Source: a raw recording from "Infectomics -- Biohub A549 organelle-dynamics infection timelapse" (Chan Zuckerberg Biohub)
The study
Live A549 human lung adenocarcinoma cells carrying fluorescent reporters are imaged in 3D over time on Mantis, a combined label-free and light-sheet fluorescence microscope. With this marker, 81 fields were filmed in each of three wells: uninfected, dengue virus (MOI 5) and Zika virus (MOI 5).

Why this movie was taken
It is one of many fields in an organelle-dynamics collection and was not chosen for what it shows, so it may be uneventful. This field is in the dengue well, B3. Left panel: fluorescence, green = CAAX-mScarlet (plasma membrane), magenta = H2B-IFP (nucleus). Right panel: label-free phase of the same field, one plane. There are 11 frames, 120 min apart, from 5 h to 25 h after infection (taking the archive's 'hours post perturbation' as the first frame); 0.260 µm per pixel. The fluorescence is a projection that may not span the cells' whole depth, shown with gamma 0.7 and fixed contrast; the brightest parts can saturate. Bleaching, drift and focus are not corrected. No channel reports which cells are infected. Fields of one well can overlap, so they are not independent replicates.

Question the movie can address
Do cell shape, plasma membrane, nuclei or phase texture change over these hours in the dengue well, and how does this compare with uninfected and Zika wells?

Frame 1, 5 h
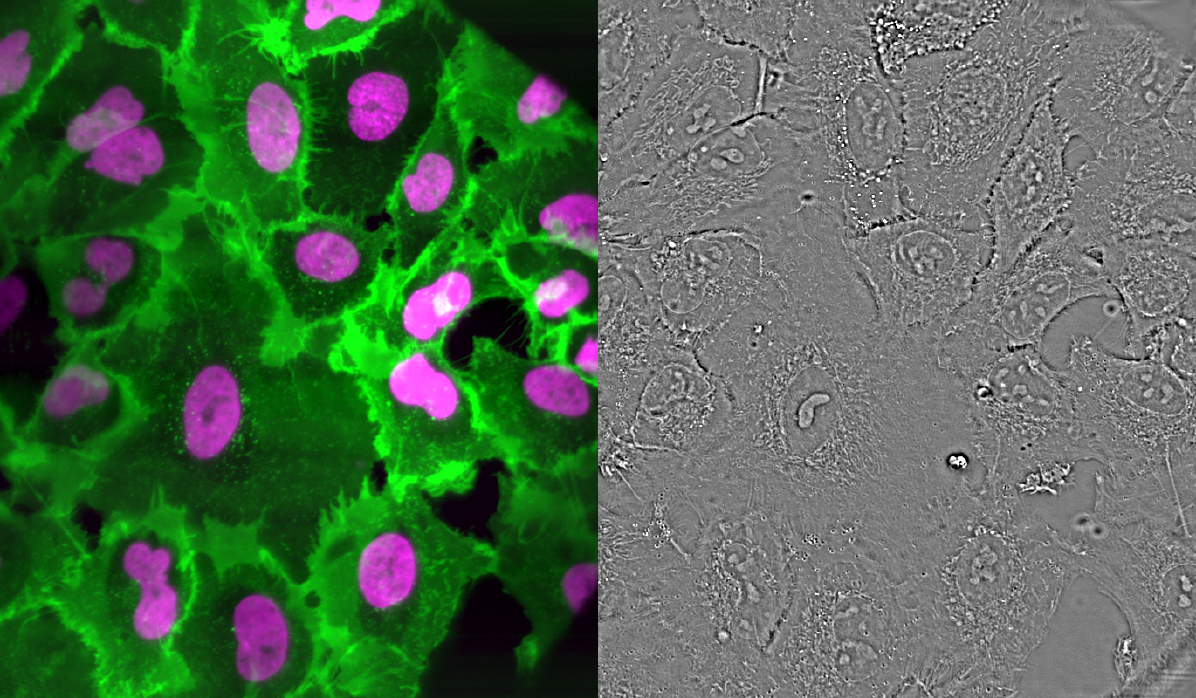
These A549 cells, an epithelial line from a lung adenocarcinoma, form a flat, adherent, nearly closed sheet that was exposed to dengue virus about five hours ago. CAAX-mScarlet, anchored by its lipid tail to the inner face of the plasma membrane, outlines each cell; H2B-IFP marks chromatin. In other work, dengue enters by endocytosis and copies its RNA on remodelled ER membranes, with new virions typically released by about a day, so filming to 25 h should span roughly a first replication cycle. It tests whether that burden alters cell shape, membrane, nuclei or organelles.

At present the cells look well spread and intact. Neighbours meet along ruffled, spiky margins that overlap or interdigitate, and thin fibres cross a remaining gap, probably filopodia or retraction fibres. CAAX puncta near several nuclei probably mark endosomes or other internal membranes. Phase shows clear nucleoli and granular cytoplasm, likely mitochondria and vesicles; one cell holds many refractile granules, perhaps lipid droplets or lysosomes. No clear mitotic figure is visible. Several nuclei are lobed or paired, and one very broad cell has a large nucleus, variation common in this aneuploid line and not evidence of infection. Which cells are infected remains unknown.

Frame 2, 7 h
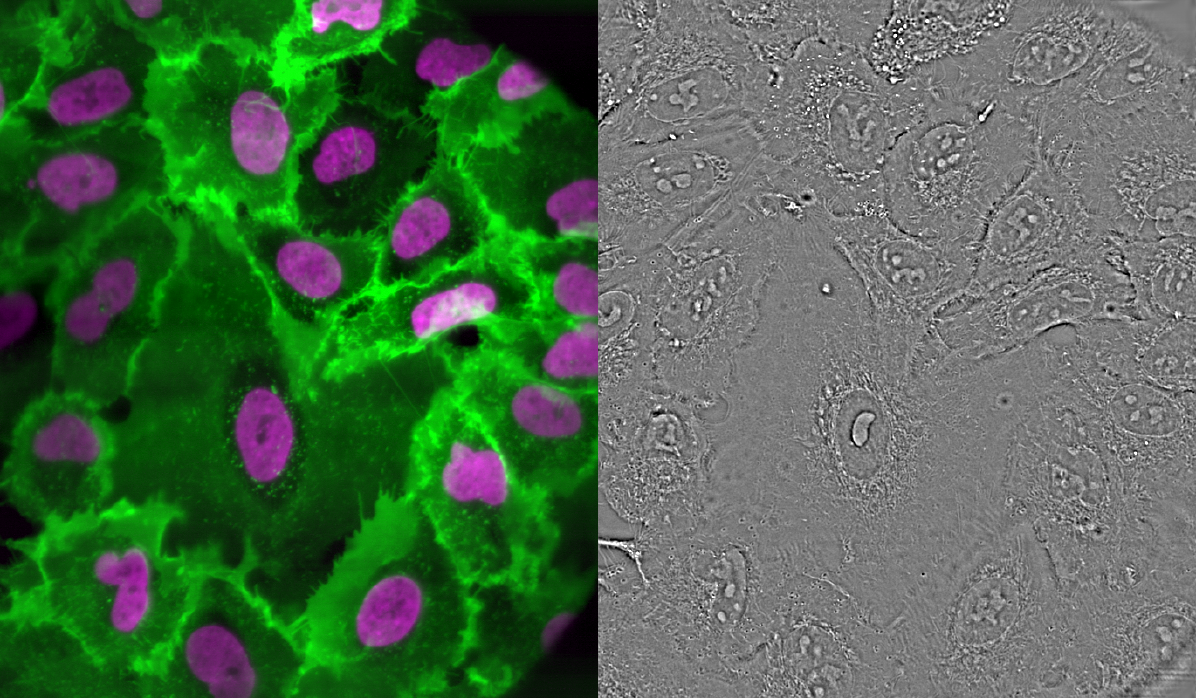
The sheet is still motile and is closing its gaps: cells slide past one another and spread into free space, normal behaviour for A549 cells and no sign yet of viral damage. The two neighbours with the strongest H2B signal have parted. One has lengthened along the shrinking gap, the other has moved away, and the very broad cell now spreads between them, its nucleus shifted the same way. A thin CAAX-positive thread spans the space, probably a membrane tether or retraction fibre. Their H2B signal has dropped, but so has that of the whole sheet, by roughly a third, and their nuclei kept nearly the same area (about 240 µm²). This is therefore more likely bleaching than flattening or a change in chromatin. They could be sister cells respreading after division, but no mitosis was seen.

Two nuclei that overlapped at 5 h are now well apart, so that pair probably belonged to two overlapping cells rather than one binucleate cell. CAAX puncta, nucleoli and granular cytoplasm persist, with no clear rounding, blebbing or nuclear condensation. Early infection could still be proceeding unseen.

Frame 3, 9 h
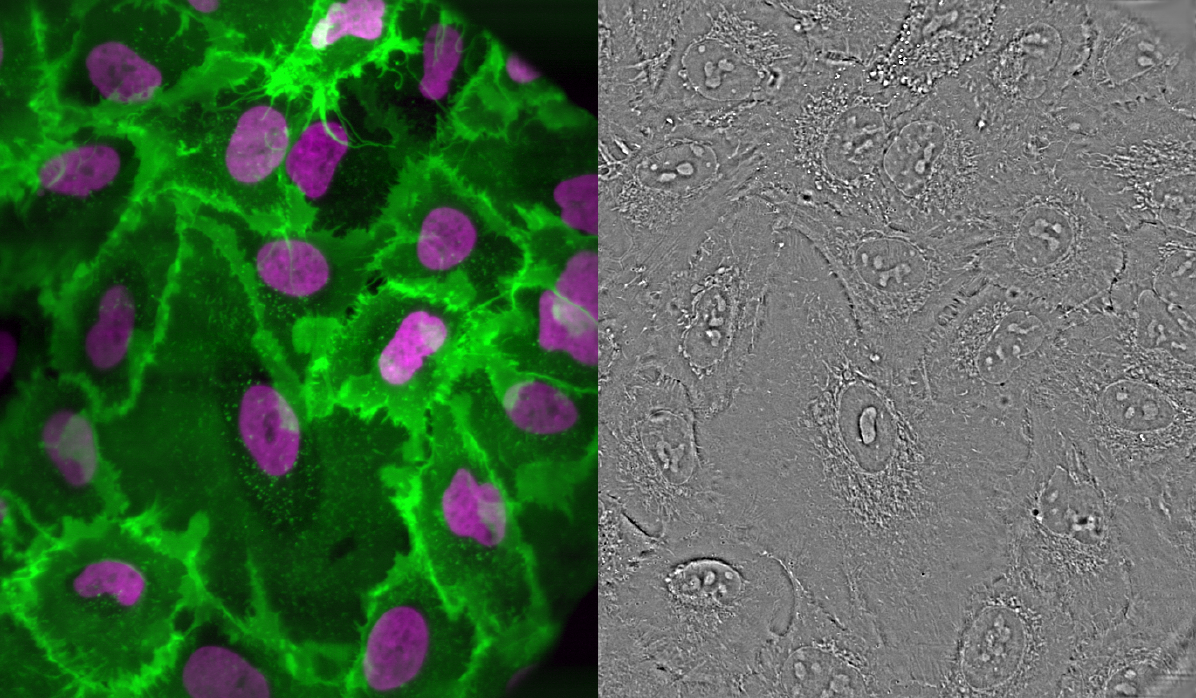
The sheet has closed the gap beside the strongest-H2B cell, and its cells are still trading territory by extending and withdrawing lamellae. That cell, stretched along the gap at 7 h, is now shorter, its nucleus has turned, and it spreads broad CAAX-rich lobes on several sides. The tether is no longer visible. The fan-shaped lamella below has largely withdrawn, so protrusion is local and reversible, probably driven by actin turnover. Patches of CAAX now overlie parts of several nuclei, most simply neighbouring lamellae crossing over or under them in projection rather than membrane entering nuclei.

In the very broad cell, CAAX puncta that ringed the nucleus now lie mostly on one side, and phase granules extend the same way, suggesting endosomes and other organelles repositioning, perhaps along microtubules. Several lobed nuclei have changed outline, so some of that lobing is reversible deformation. The granule-rich cell trails curved fibres, probably left by a retracting edge. No death or mitosis is evident, and none of this is specific to dengue.

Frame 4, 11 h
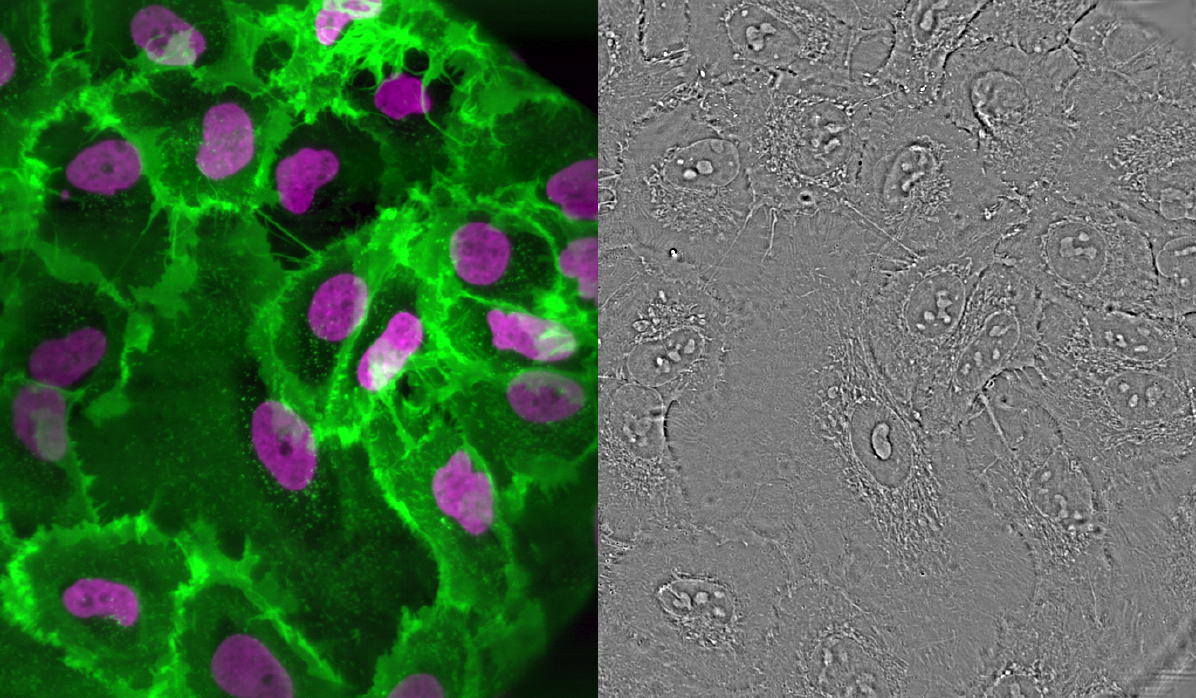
The cells are exchanging neighbours, and those right of centre are now packed more tightly. The cell that sat above the very broad one has slid down against the strongest-H2B cell, whose nucleus is now narrower and overlain by more CAAX, consistent with crowded, overlapping edges. Straight CAAX-positive threads, also visible in phase, trail from the moved cell toward its former neighbour, most likely retraction fibres left at adhesions that had not yet let go. The low-CAAX area there may be a weakly expressing or very thin cell rather than bare substrate.

The very broad cell has advanced into the vacated territory. Its granular organelles, mostly below the nucleus at 9 h, now form streaks above and below it, probably mitochondria and vesicles drawn out along microtubules as the cell reshapes. Of two nuclei that lay side by side near the top, one is now strongly indented, again suggesting mechanical deformation. No death or mitosis is evident, and nothing here distinguishes dengue from ordinary migration.

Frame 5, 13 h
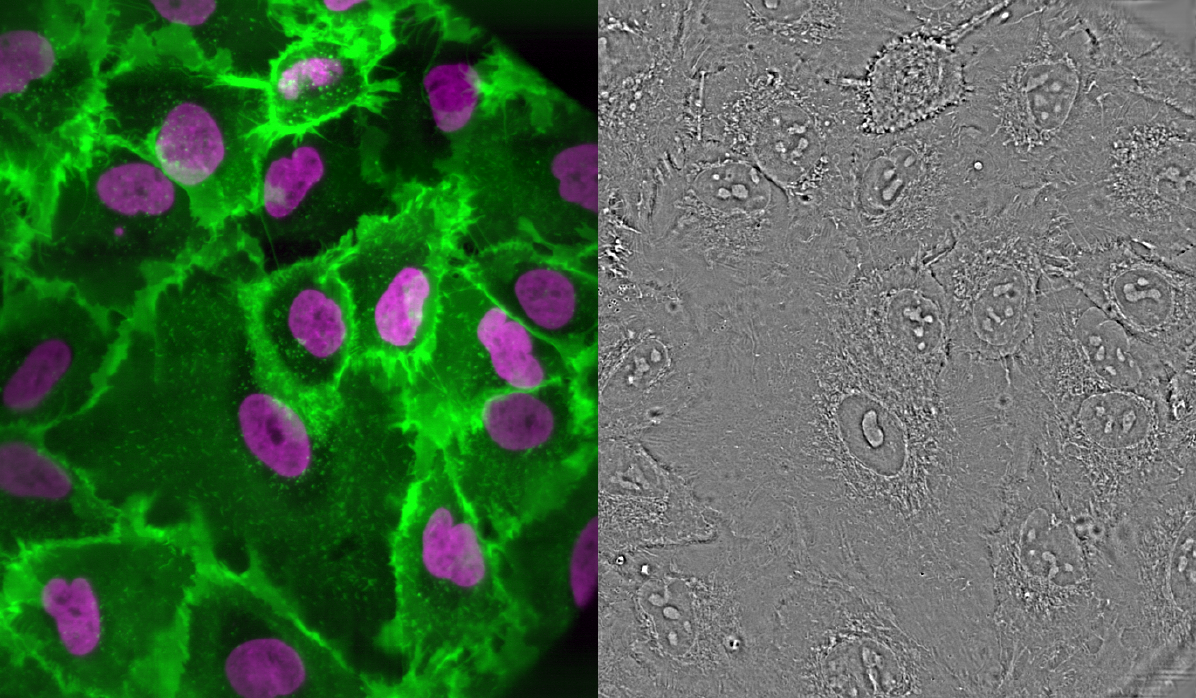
One cell near the top has partly pulled in its margins while its neighbours stay flat. Its CAAX-rich edge surrounds a compact body with thick arms and spikes, and phase shows a dense, beaded outline, so membrane is probably folding over a thicker cell still held by retraction fibres. This could be migration, pre-mitotic rounding or the start of detachment. Its H2B is mottled but shows no clear condensed chromosomes or fragmentation, so the next frames must decide.

The strongest-H2B cell has escaped its crowding: it advanced into the low-CAAX area with a ruffled front and trails fibres behind. Its nucleus has widened again, supporting reversible compression. The very broad cell's granules have drawn back around its nucleus, so their streaks were transient.

A small H2B body keeps pace with one nucleus on the upper left, probably a micronucleus, common in aneuploid lines. No change is identifiably dengue-specific.

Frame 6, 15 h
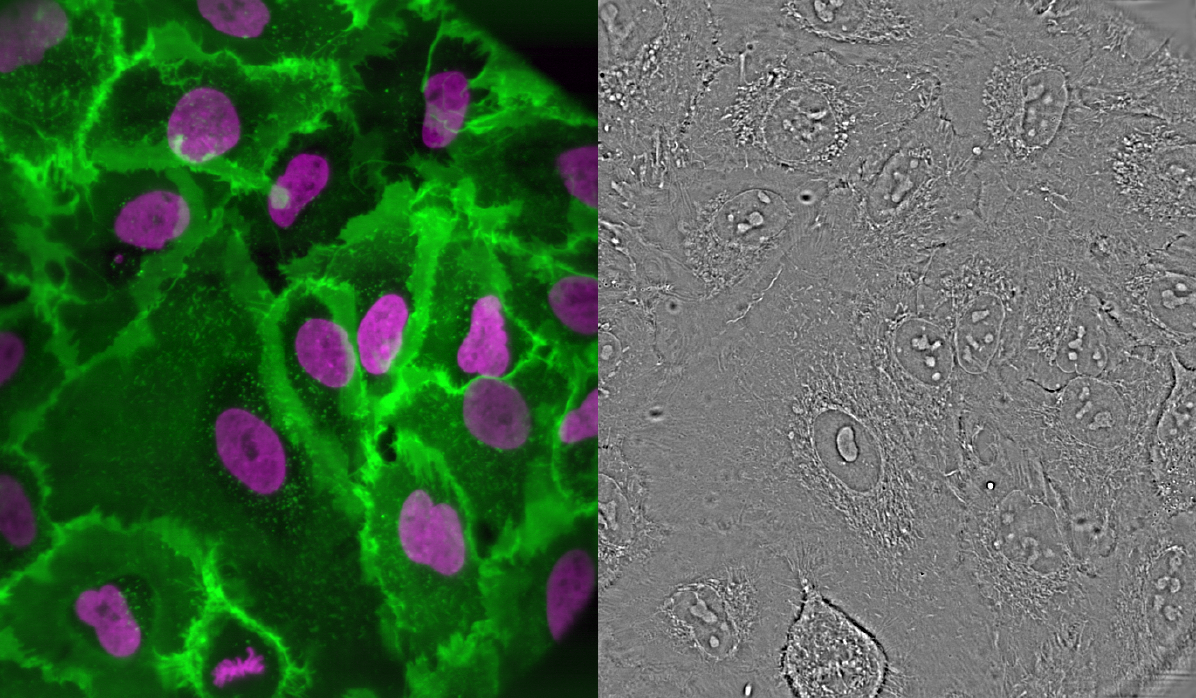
One cell at the lower edge has entered mitosis, the first clear division in this movie. At 13 h it was flat with a rounded interphase nucleus and visible nucleoli. Now its H2B is condensed into a ragged bar, consistent with a metaphase or late prometaphase plate seen edge-on. The cell has drawn up into a dense teardrop under CAAX-rich margins, still tethered at its tip. Probably CDK1 activity drove chromatin condensation and nucleolar loss while actomyosin rounded the cortex. At least this cell can still cycle, though its infection status is unknown.

The compact cell near the top has gone, and its site holds only thin, spread membrane from neighbours. Its bright, mottled nucleus is missing and no daughter pair lies there, so it did not simply respread or divide in place. It either crawled out past the nearby field edge or detached, possibly dying; with no debris left and a two-hour gap, this cannot be settled.

The strongest-H2B cell keeps a broad upper lamella, while its nucleus has moved back beside its neighbour's. The lobed nucleus to its right has become pear-shaped, further evidence of mechanical deformation. Another dense, drawn-in cell has appeared at the right edge; its fate is open.

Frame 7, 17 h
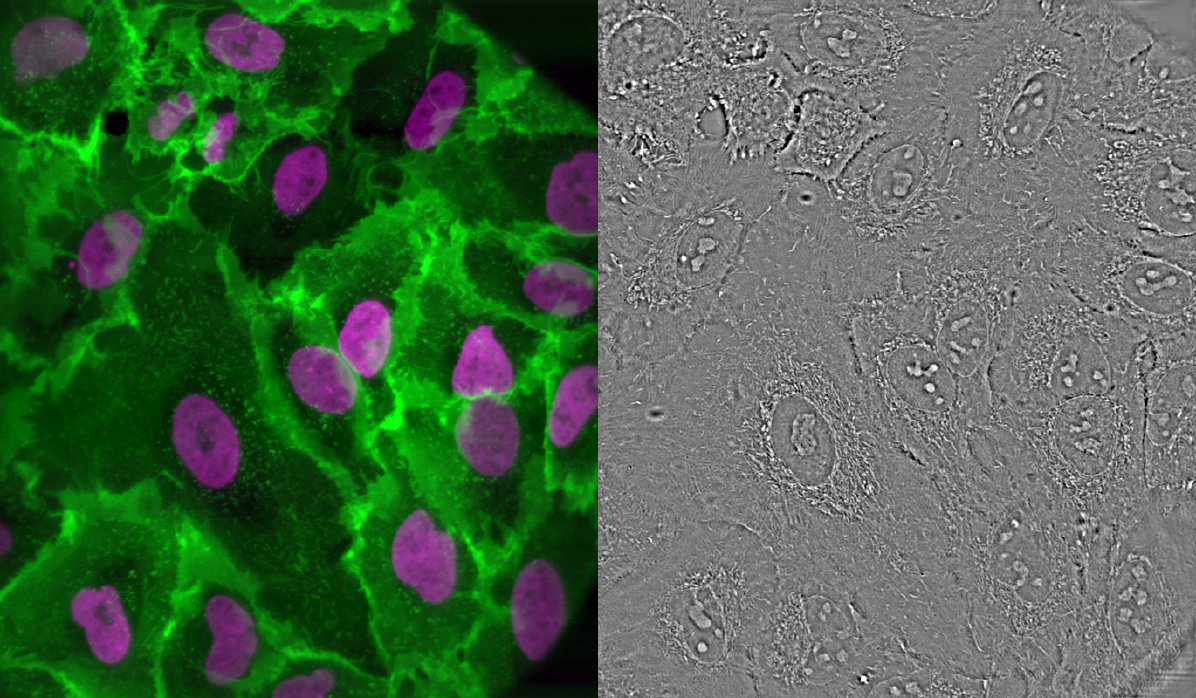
The sheet is still dividing. The cell in metaphase at the lower edge has apparently finished: in its place lie a kidney-shaped nucleus and another cut off by the field edge, probably its daughters. Their cells have flattened and nucleoli are visible again, so mitotic exit and respreading took under two hours. The kidney-shaped nucleus curves around a compact cluster of granular organelles.

A second division probably fell entirely between frames. The upper-left cell with the large, round nucleus (about 300 µm²) has been replaced by two small, narrow, roughly parallel nuclei (about 100 µm² each) in compact neighbouring bodies. Their folded H2B and the ruffled, spiky CAAX around them suit daughters that have just split and are reattaching, though the plate and furrow were not seen. Folded nuclei alone could suggest dying cells, but the matched pair favours division.

The very broad cell has remodelled its nucleolus. Until 15 h phase showed one smooth, compact, high-contrast body; now it is patchy, ragged and fainter, in a nucleus of unchanged outline whose neighbours keep sharp nucleoli. Altered ribosomal RNA synthesis, stress or cell-cycle change could each do this; infection is only one possible cause.

The drawn-in cell at the right edge looks flatter, so its contraction was probably reversible.

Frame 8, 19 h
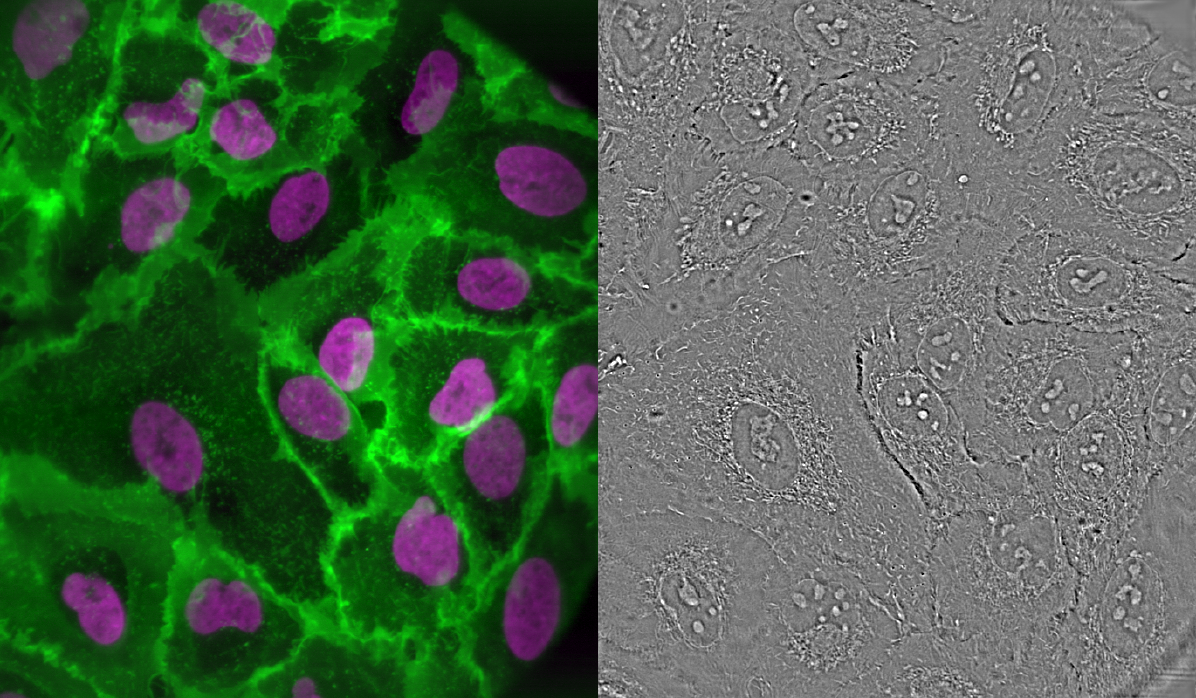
The two putative daughters at upper left are completing mitotic exit, which strengthens the case for an unseen division and argues against death. Their narrow, folded nuclei have about doubled in area and moved apart, nucleoli are distinct in phase, and the small gap beside them has closed as the cells respread. Nuclear import and chromatin decondensation probably drive the swelling. One nucleus is rounding while the other stays bent around a round, granular cluster of organelles. The kidney-shaped daughter at the lower edge, with several nucleoli, has a similar cluster in its indentation. Organelles gathered at the centrosome after division could mould a nucleus this way; dengue also remodels perinuclear ER, but nothing here identifies the cluster.

Elsewhere, the sheet keeps rearranging. Two right-hand cells have moved inward, and the very broad cell's nucleus has shifted away from the paired cells, its nucleolus still ragged. The broad CAAX band between them is now a sharp rim, matched by a strong phase edge, so the lower paired cell has probably withdrawn an overlapping lamella and thickened its margin. A small low-CAAX space has opened beside it, perhaps a gap left by retraction.

No rounding death or distinct cytopathic change is evident at 19 h; infection could still be proceeding without it.

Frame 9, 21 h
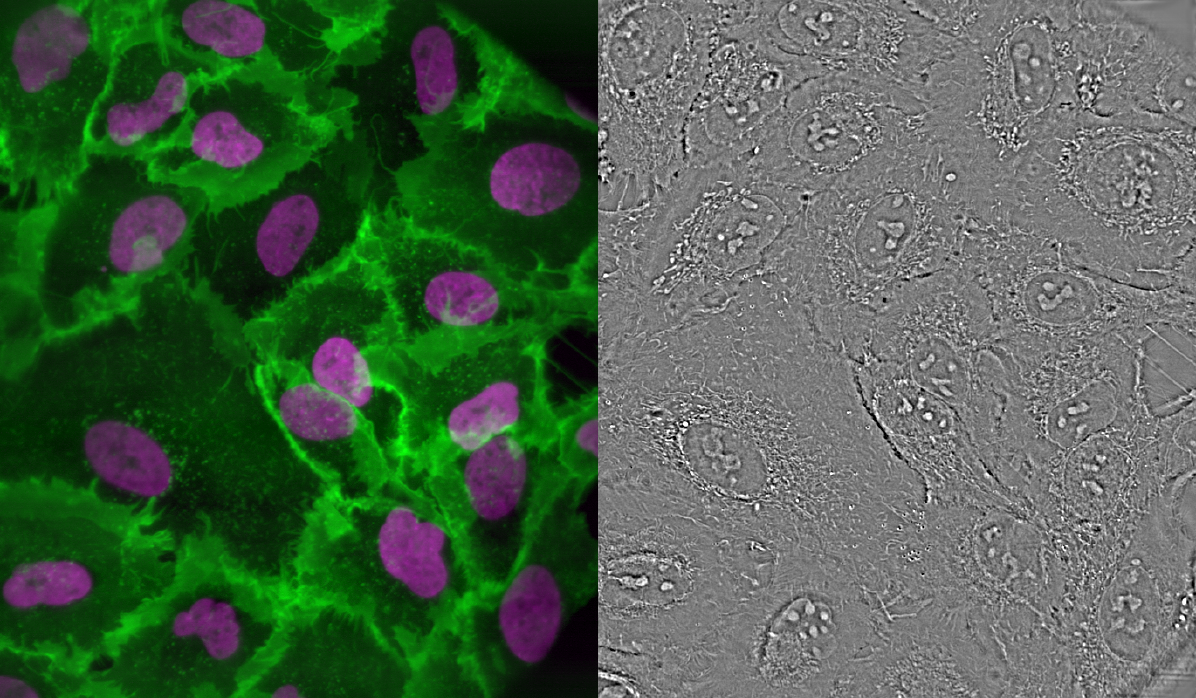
The sheet is opening a gap at its right edge as neighbouring cells pull apart. The cell beside the pear-shaped nucleus has moved outward, its nucleus now mostly out of view, while the cells to its left have kept their places or shifted inward. Straight, thin fibres cross the CAAX-poor space and show in phase, most likely retraction fibres still anchored to the substrate. This looks like motility rather than death, since no rounded remnant or nuclear fragment lies there.

The small low-CAAX space beside the paired cells has enlarged within a bright, curved rim, supporting local retraction, though a very thin lamella could still cover it. Meanwhile, the cell above has replaced its sharp lower edge with a broad, ruffled lamella.

The very broad cell's nucleus has moved farther left and turned, with more granules trailing on its right. The lower kidney-shaped daughter's nucleus has become more lobed and its phase outline denser, perhaps as the cell thickens. Its H2B is not fragmented, so nothing here is specifically viral.

